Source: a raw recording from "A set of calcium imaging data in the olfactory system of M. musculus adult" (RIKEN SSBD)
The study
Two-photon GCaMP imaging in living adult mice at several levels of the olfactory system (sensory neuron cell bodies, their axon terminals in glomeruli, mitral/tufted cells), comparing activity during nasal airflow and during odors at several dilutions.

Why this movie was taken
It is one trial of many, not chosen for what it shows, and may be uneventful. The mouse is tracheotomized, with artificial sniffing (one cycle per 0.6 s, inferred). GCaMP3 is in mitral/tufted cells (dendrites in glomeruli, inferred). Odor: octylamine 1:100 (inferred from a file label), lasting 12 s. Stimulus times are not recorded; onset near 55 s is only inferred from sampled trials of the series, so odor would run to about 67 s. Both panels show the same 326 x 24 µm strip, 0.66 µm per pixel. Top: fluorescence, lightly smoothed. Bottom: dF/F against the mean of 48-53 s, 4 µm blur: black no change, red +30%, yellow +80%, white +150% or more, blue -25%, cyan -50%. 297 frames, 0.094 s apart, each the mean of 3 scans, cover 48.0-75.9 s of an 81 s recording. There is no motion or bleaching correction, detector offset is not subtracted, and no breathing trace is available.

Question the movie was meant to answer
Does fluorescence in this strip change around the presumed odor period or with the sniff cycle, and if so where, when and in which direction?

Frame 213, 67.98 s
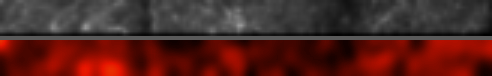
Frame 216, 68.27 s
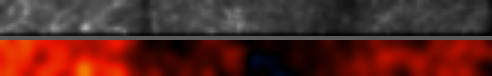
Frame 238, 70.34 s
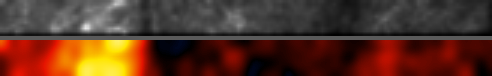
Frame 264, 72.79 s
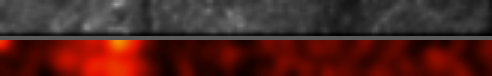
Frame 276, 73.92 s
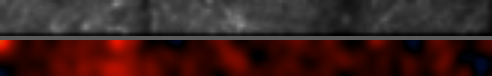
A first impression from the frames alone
The first glomerulus fires a second, sniff-paced response about 1 s after the presumed odor offset. Seen: GCaMP3 falls to about +15-20% by 68 s, re-ignites at 68.2 s, exceeds +100% near the seam by 69.5 s, and wanes over about 5 s with beats 0.6 s apart. My earlier trial comparison found the same dip and restart in every octylamine trial of this strip. Beating argues against one rebound burst. A simply later offset fits poorly because the second stretch was already released at 67.2 s. Inference: sensory terminals or tufts may recover from adaptation or presynaptic inhibition and meet residual odor, or this may be a true off response. Sustained glomerular off responses are reported as uncommon, so a large, repeatable one deserves a second look.

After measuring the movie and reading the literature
Smell-evoked activity stops, then restarts after odor ends
In one smell-processing unit of one mouse's brain, activity drops for about a second when the odor seems to end and then returns, beating with each artificial sniff for about five seconds, in all four trials examined; the cause is untested, and odor lingering in the nose or tubing could produce it as well as a true "off" signal.

The tests that would settle the cause could not be run: there is no odor trace, no blank, no second duration and no movie of the sensory terminals. What can be said is what is seen.

In one glomerulus of one mouse, in 4 of 4 octylamine trials, mitral/tufted fluorescence that had adapted during the odor collapses within about a second of the inferred odor end and then climbs again. Near the seam the rise is 74-86 points against at most 8 in baseline; in the far half it is 25-34 against at most 18. In the main movie it runs from +31% at 68.1 s to +117% at 69.7 s and is gone by about 74.7 s.

Processing does not make it. Each frame averages three scans (0.094 s), which can blur a beat but not create a two-second rise. The raw gray strip shows it as well as the blurred dF/F panel, in both halves of the strip. The excerpt contains baseline before and decay after. Percentages are nominal because detector offset is not subtracted. The 24 µm strip samples part of a glomerulus, and drift changes by 0.2 px or less between dip and peak.

Odor end is inferred from the second glomerulus, suppressed at 55.1-55.3 s and released 12.05 s later in the three trials with a clean clock. A later single offset is therefore unlikely. The beat keeps its phase across the dip within -0.07 to +0.10 cycle in 4 of 4 trials. One beat is missing near the seam, so a pump skip of whole cycles is not excluded.

The rebound reuses the late-odor pattern of the glomerulus (r 0.74-0.89 after removing brightness) and not the early one. That suggests renewed odor drive of the adapted state, but a more excitable circuit driven by airflow would look similar. Against a shared stimulus cause, the third glomerulus restarts above baseline noise in only 1 or 2 of 4 trials, and the second does not return to its odor-period suppression. Against simple adaptation, a toy washout model does not overshoot, while the near half reaches 1.15-1.58 of its pre-offset level.

I hold lingering or irregular odor at about 55% and a circuit off response at about 35%. The first reader's observation stands; its mechanism is untested.

Off responses in mouse bulb are known: PMC3578271 (2% of responding glomerular regions) and PMC13066794 (mostly units not excited by the odor). What is left is the on, silent, on-again sequence within one glomerulus, not found in the passages I read. The source paper was not available.

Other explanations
1. True circuit off response (release of lateral or presynaptic inhibition, or mitral/tufted rebound), about 35%. For: glomerulus 2 is released at 67.2 s in the same field; near-half rebound exceeds the pre-offset level in 4 of 4; glomerulus 3 lacks a reliable rebound, so the event may be glomerulus-specific. Against: it starts about 1 s after offset, after a fall; it is paced by sniffs for 5 s; it shares the late-odor pattern. The last two are also compatible with airflow driving a more excitable circuit, so they do not exclude it.

2. Sniff pump skipping one or a whole number of cycles when the valve closes, about 5%. One beat is missing in the raw near-half trace of trials 22-24. Kept phase excludes pauses of other lengths, not this one. A skipped sniff alone would not explain the overshoot (inference).

3. Odor simply ends later, under 5%: contradicted by the 12.05 s interval in glomerulus 2 (3 of 3 trials with a clean clock).

4. Motion, focus, saturation, light spread, under 2%: lateral shift changes 0.2 px or less between dip and rebound, no saturated pixels to speak of, changes absent or opposite in glomerulus 2 in fixed windows.

5. Depolarization block or saturation released as concentration falls: may contribute, but alone predicts a rise without the dip (inference).

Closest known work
Nearest opened: PMC13066794 (passages read). Same: mitral/tufted glomerular calcium imaging in mouse, odor-specific activity after offset, release of inhibition proposed, odor timing checked with a photoionization detector. Differs: awake GCaMP6f mice, 5 s odors, off activity mostly in units not excited by the odor and anticorrelated with it. Left as new: excitation, about 1 s of near silence and sniff-paced re-excitation in the same glomerulus, in its late-odor pattern.
- PMC3578271 (passages read). Off responses in mouse bulb verified by changing duration; 2% of 91 responding glomerular regions, 3% of responding cells; rebound after inhibition in 4 of 7 cells. Differs: juxtaglomerular neurons; passages show no on, dip, second-on sequence.
- PMC6397952 (passages read). Mitral/tufted cells signalling concentration decrements; spikes, not a 5 s train.
- PMC8059884 (passages read). Slow, biphasic and prolonged glutamate input to mitral/tufted dendrites; no second peak in the passages.
- PMC4585128 (passages read). Habituation after 30 s odor recovers over minutes and is peripheral; argues against full receptor recovery within 1 s.
- PMC7198493 (passages read). Depolarization silencing of receptor neurons, in OMP knockouts; mechanism lead only.
- PMC9925048 (passages read). Offset motif in locust receptor neurons, which are inhibited during odor, unlike here.
- PMC3761593 (post-odor afterimage; reference seen) was not readable.

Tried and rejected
- Duplicate or spliced frames: none in 22-24; frozen block in 25, away from the event.
- Motion and saturation: rejected.
- My own claim that glomerulus 3 shares the rebound: withdrawn; 1 of 4 or 2 of 4 trials beat baseline.
- My own claim of a weak beat in the dip, used to reject a pump pause: withdrawn as filter ringing.
- Late single offset: rejected by glomerulus 2 step times.
- Trial 25 as a shorter-odor test: rejected, its clock lost time.
- Sniff phase as a concentration gauge: far-half beats shift by about 60-100 degrees at the restart; not interpreted without a breathing trace.
- Single-adaptation washout model: gives dip and partial restart, not overshoot or timing.
- Presynaptic (GABA-B, D2) mechanism: nothing here bears on it.

